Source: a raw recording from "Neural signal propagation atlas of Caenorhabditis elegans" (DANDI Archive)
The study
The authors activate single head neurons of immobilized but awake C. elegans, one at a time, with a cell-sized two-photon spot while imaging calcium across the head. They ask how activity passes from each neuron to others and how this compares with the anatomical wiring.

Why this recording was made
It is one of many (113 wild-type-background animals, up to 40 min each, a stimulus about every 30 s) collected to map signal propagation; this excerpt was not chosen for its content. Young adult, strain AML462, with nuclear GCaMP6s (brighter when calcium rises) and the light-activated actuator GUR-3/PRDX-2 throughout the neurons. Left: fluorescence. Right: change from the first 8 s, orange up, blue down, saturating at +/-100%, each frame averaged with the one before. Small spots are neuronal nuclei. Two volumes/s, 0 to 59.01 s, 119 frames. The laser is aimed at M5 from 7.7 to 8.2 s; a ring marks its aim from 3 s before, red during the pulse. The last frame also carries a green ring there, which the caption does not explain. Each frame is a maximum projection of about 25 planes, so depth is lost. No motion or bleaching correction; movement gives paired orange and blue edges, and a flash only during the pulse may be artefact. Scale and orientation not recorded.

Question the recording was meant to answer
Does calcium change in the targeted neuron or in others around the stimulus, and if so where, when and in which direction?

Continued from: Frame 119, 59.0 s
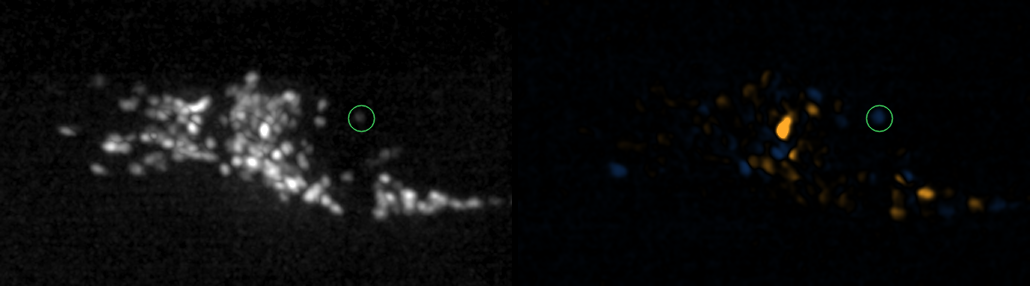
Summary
The imaged system is the worm's head nervous system, read through nuclear GCaMP6s, which follows depolarization-driven calcium entry with some delay. M5, a pharyngeal motor neuron, is quiet until its light pulse. It brightens at 8.0 s and is back at baseline by 8.5 s, probably a laser flash. Calcium then builds: M5 is up by 9.0 s and peaks near 12–12.5 s, almost fivefold above rest. It stays high until about 24.5 s, clears unevenly, and is at baseline by 38–39.5 s. The lag and long duration fit slow GUR-3/PRDX-2 drive followed by calcium removal.

A dim ventral neuron at the rear of the posterior ganglion rises in the same volume as M5, peaks at 11–11.5 s and is at rest by about 21.5–23 s. The nucleus just anterior to M5 ramps up until 15 s, holds to about 20 s and has mostly faded by 23–24 s. A small nucleus near the ventral neuron rises more briefly, peaking at 15.5 s. A probable retrovesicular neuron rises from about 16 s, peaks near 22 s, fades unevenly past 40 s and rises again from about 54 s. A rear posterior neuron climbs slowly to a plateau near double its resting brightness from about 30 s. From about 47.5 s another posterior neuron activates strongly while M5 rests. Many faster fluctuations fit tissue movement.

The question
The movie answers this clearly for M5 and partly for other neurons. M5's calcium rises after the pulse, and the 10.5 s and 23.0 s frames show it confined to one nucleus; by 39.5 s it is gone. The ventral neuron also rises, already at 9.0 s and several-fold by 10.5 s, and it makes no other transient in the recording. The anterior neighbour rises weakly at 10.5 s, strongly at 15.5 s and only moderately at 23.0 s. These two are the best follower candidates, though stray light or coincidence remain possible, and the ventral neuron's order relative to M5 cannot be resolved. The retrovesicular rise (16–23 s) and the slow rear posterior rise are likely calcium but cannot be tied to M5 from one trial. Decreases occur but are unexplained: M5 sinks from about 42 s to half its pre-stimulus level and then lower, and the foremost ventral nucleus dims from about 18 s. General bleaching does not account for them, since the nuclei as a whole keep their brightness; depth movement, lower calcium or, in M5, reporter bleached by the pulse could.

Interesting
1. Two neurons rise within about two seconds of the pulse but lose most of their calcium by 23 s, while M5 stays high until about 24.5 s. If M5 drives them, transmission may adapt; otherwise they responded independently. The responses and their early decline are fairly certain, the coupling is not. Repeated trials, aim offset onto neighbouring tissue, and unc-13 (synaptic) or unc-31 (dense-core vesicle) mutants would separate these.

2. The retrovesicular neuron rises about eight seconds after the pulse, outlasts M5 and brightens again late, when M5 is at rest. This could reflect extrasynaptic peptide signalling, for which M5 is predicted to have many targets outside the pharynx (PMC7615469), or ongoing spontaneous activity; the second rise favours the latter. A calcium rise is likely; a link to M5 is weakly supported. Repeats with sham pulses, cell identification and unc-31 animals would test it.

3. The late posterior neuron climbs from about 47.5 s to about fivefold its resting level by 54 s and stays high. This may be a spontaneous shift between network states. The rise is convincing, its cause is not. Longer motion-corrected recordings without stimulation, with identified nuclei, would show whether the pattern recurs.

